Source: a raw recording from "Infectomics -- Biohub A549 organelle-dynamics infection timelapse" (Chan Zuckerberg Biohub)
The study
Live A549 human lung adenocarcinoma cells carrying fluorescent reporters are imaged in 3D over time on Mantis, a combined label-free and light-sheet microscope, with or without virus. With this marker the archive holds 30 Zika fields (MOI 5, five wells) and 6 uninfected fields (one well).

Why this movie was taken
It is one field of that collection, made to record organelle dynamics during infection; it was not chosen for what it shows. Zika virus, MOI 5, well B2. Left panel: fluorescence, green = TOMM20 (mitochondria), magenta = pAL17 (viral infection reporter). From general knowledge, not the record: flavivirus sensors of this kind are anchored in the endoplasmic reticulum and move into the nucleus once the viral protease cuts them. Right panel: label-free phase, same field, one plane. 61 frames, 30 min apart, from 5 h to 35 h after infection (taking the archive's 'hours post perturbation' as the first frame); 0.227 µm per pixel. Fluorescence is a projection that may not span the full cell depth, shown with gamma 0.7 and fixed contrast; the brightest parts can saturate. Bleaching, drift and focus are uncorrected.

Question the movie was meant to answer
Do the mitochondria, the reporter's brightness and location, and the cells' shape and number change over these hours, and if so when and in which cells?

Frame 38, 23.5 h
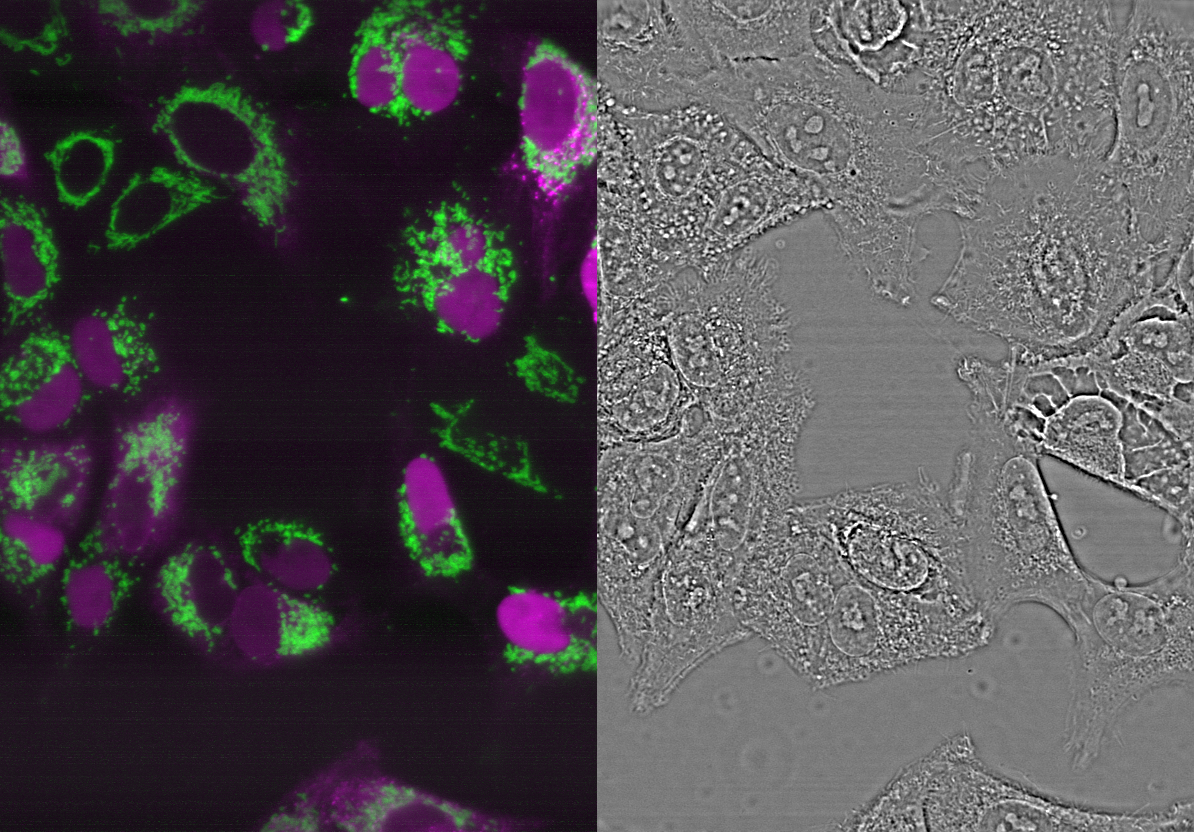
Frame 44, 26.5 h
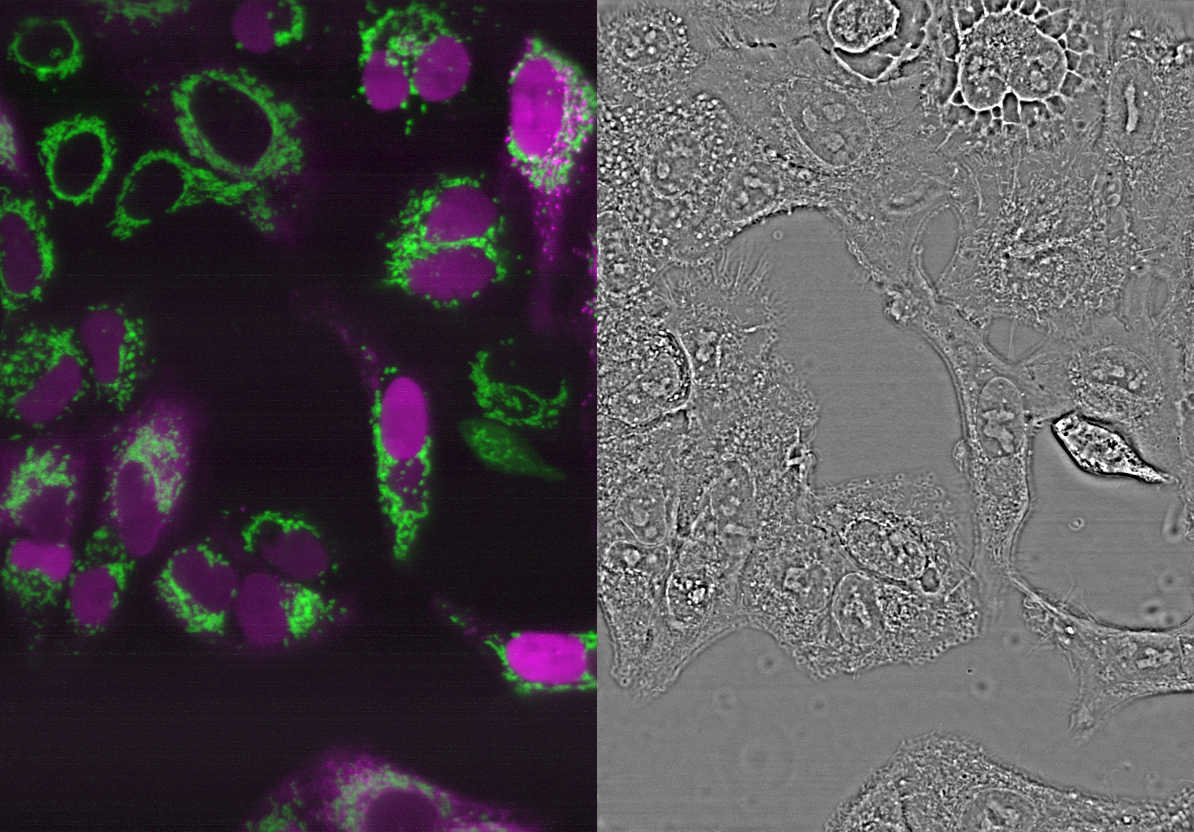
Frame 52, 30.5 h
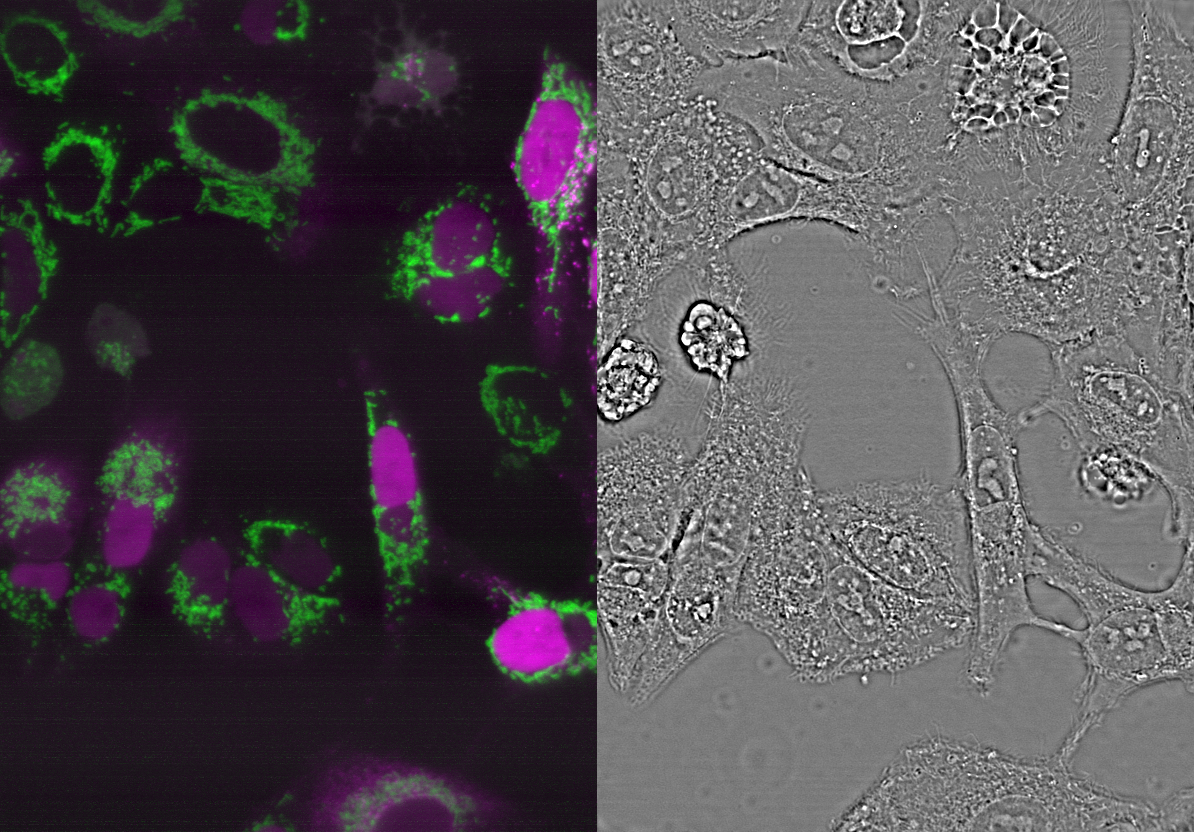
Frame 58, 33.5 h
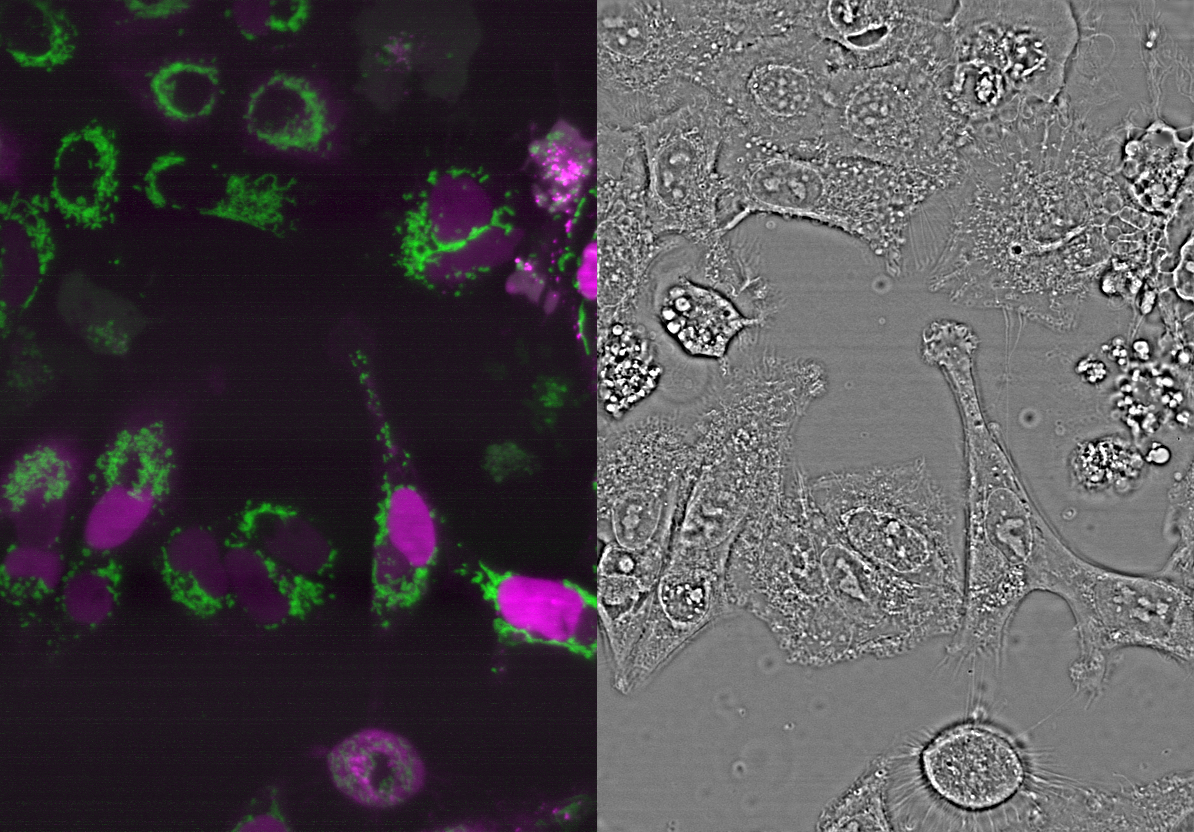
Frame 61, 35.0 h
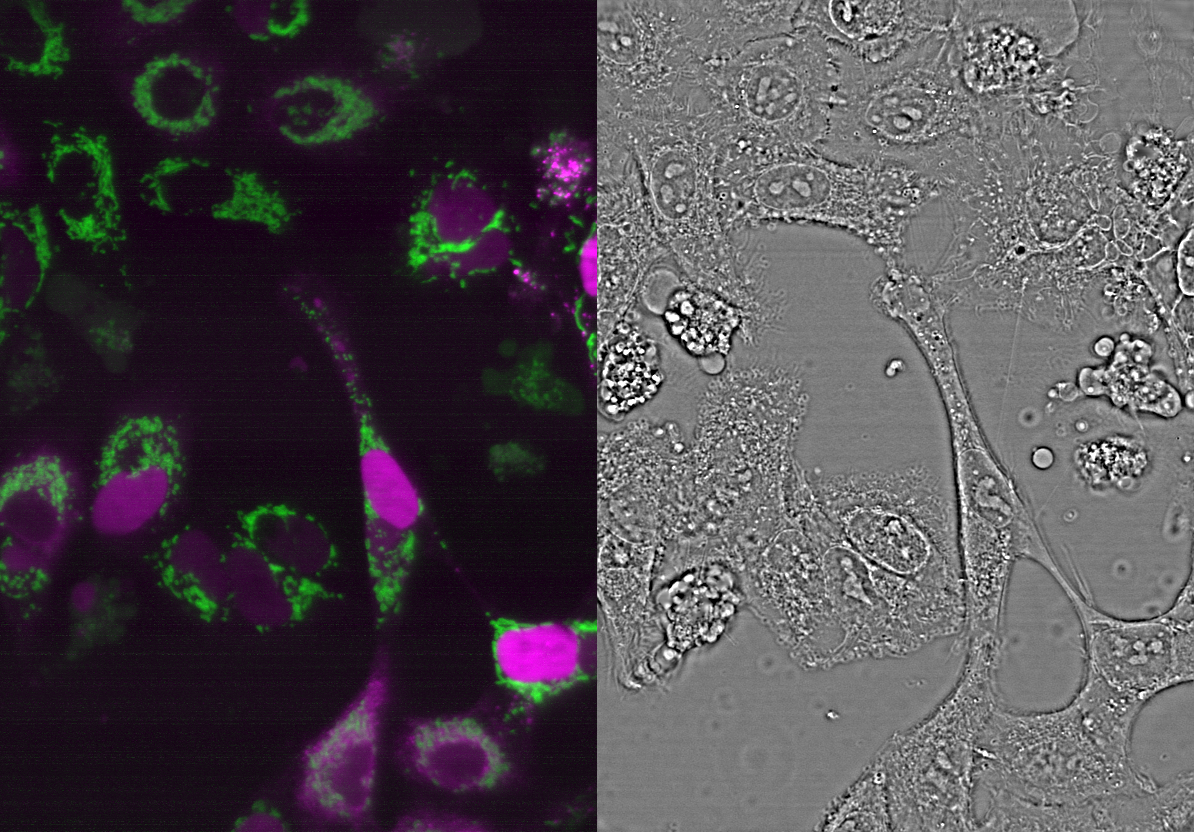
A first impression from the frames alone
A mitochondria-free round zone forms beside the nucleus after the switch, now in a third cell that switched much later. Seen: the spindle cell switches near 14 h and has the zone from about 21 h, sharply bounded and holding faint reporter by 28-29.5 h; the lower-right cell has one later. The left-island cell whose nucleus fills at about 28-30 h then opens a clear hole in its perinuclear mitochondrial mass from about 31.5-32 h to 35 h. The same order in a cell shifted by many hours suggests that the zone belongs to infection stage and not to time in culture. Established: flaviviruses remodel ER into replication compartments next to the nucleus. Inference: the zone may be such a compartment pushing mitochondria aside; a swollen Golgi, centrosome region or vacuole could look alike.

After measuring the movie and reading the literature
Zika-infected cells grow a mitochondria-free zone by nucleus
In some Zika-infected lung cells whose infection sensor has moved into the nucleus, a round mitochondria-free zone grows beside the nucleus and can dent it, most likely the virus's known replication factory, though no stain here proves that.

What the zone is made of could not be tested: there is no ER, viral-protein, dsRNA or Golgi label and no 3D stack. What can be tested is whether it exists and whether it goes with infection.

It exists in 3 of 3 named cells. In the spindle cell, mitochondria beside a reporter-positive nucleus open into a pocket at 16.5-17.5 h, earlier than first reported, and by 21-22 h a sharp disc about 6 um wide dents the nucleus and holds a few mitochondrial dots. The lower-right cell has its hole at 16.5 h, so it is not later. In the island cell nuclear reporter rises from about 26 h and the hole is clear from 30.5-31.5 h. Fluorescence is a projection, which could hide or create gaps by overlap; but the spindle cell is isolated and single-plane phase shows a granular disc at the same place. Display contrast cannot explain mitochondrial signal several-fold above the zone.

It goes with switching, but in a minority. At 26.5 h, blind to the reporter, I found a clear zone in 5 of 24 switched cells across four Zika wells, 0 of 18 unswitched and 0 of 18 uninfected cells (p = 0.008 against the rest, 0.06 against uninfected alone). I recognised one of the five. Adding doubtful cells gives 7, 2 and 0. An earlier blind score was not significant (6 of 30 against 2 of 28 uninfected), nor was a strict automatic test (2 of 29 against 0 of 18), which missed the visible spindle zone; a looser cut favoured switched cells. All uninfected cells are from one well. Time courses in three other wells show pockets enlarging after switching. Onsets 10 h or more apart in one field suggest infection stage rather than culture time; no delay distribution was measured.

The best explanation, by inference, is the Zika replication compartment. Electron microscopy has mitochondria surrounding but not entering Zika factories in one glioblastoma line (PMC8435300). Live ER imaging shows perinuclear compartments rising from 16 h (PMC10754076). These form around the centrosome with Golgi at the surface (PMC13517270), so a Golgi reading is partly the same structure and is not excluded. A related dengue sensor enters the nucleus from about 8 h (PMC9640912).

The record has no paper and does not report it. What is left as new is small: the order of sensor switch and mitochondrial exclusion in a few living cells. Staining filmed cells for dsRNA, NS3, ER and Golgi would decide.

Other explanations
1. Golgi/centrosome region alone, about 12%. For: same place; the Zika compartment itself forms around the centrosome with Golgi at its surface, so it overlaps with the favoured view. Against: 0 of 18 uninfected cells with a clear disc; it enlarges after switching. Not excluded without a Golgi stain.
2. Fluid vacuole, about 3%. Against: granular low-contrast phase body; reporter above background, though out-of-focus reporter could contribute.
3. Time in culture or light damage, about 3%. Against: uninfected fields filmed for the same hours lack it; onset differs by 10 h or more within one field.
4. Projection or overlap with a neighbour, about 2% for the clear cells. Against: isolated spindle cell, and the same body in single-plane phase. In crowded cells it remains possible, and one automatic hit in a crowded group may be such a gap.
5. Nuclear lobing mistaken for a zone: both uninfected positives in the first blind score had kidney-shaped or lobed nuclei; a scoring error, not an explanation of the clear discs.

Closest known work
Nearest: PMC8435300 (opened at passages): EM of Zika-infected glioblastoma cells; mitochondria surround viral factories and are not inside them in one line, but lie close to altered ER in another; its Fig. 2 caption says so. Same exclusion; differs in being electron microscopy of preserved cells, with no live timing or protease reporter.
PMC10754076 (opened): live super-resolution ER imaging in Zika-infected HeLa cells; clusters grow, merge and converge into perinuclear main replication compartments of 50-300 um2, rising from 16 hpi. Same place and hours; ER label, and no mitochondrial measurement in the passages read.
PMC13517270 (opened at passages): toroidal Zika compartment adjacent to the nucleus, around the centrosome, with Golgi at surface or core. Same location; the passages returned contain no mitochondrial result.
PMC9640912 (opened at passages): ER-anchored protease reporter enters the nucleus in dengue infection from about 8 h, correlated with rising perinuclear ER signal. Same sensor principle; dengue, no mitochondrial label.
Cortese et al. 2017, cited there, was not found or opened.
Left as new: only the live order, sensor switch then mitochondria-free zone, in a handful of single cells, with the zone visible in phase.

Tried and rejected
Largest mitochondria-free circle by time in the three cells: lost the spindle cell, noisy; only the island nuclear trace is used. Nuclear solidity as a measure of indentation: dominated by segmentation error. Switched-nucleus counts per field: some false hits in uninfected fields, so used only for sampling. First blind score: small tiles, repeated cells, not significant. Unblinded colour tiles, about 10 of 28 switched against 0 of 28 uninfected: includes repeated cells and is superseded by the blind score. Automatic enclosed gap: insensitive, strict cut not significant. First reader's later zone in the lower-right cell and 21 h onset in the spindle: not supported.

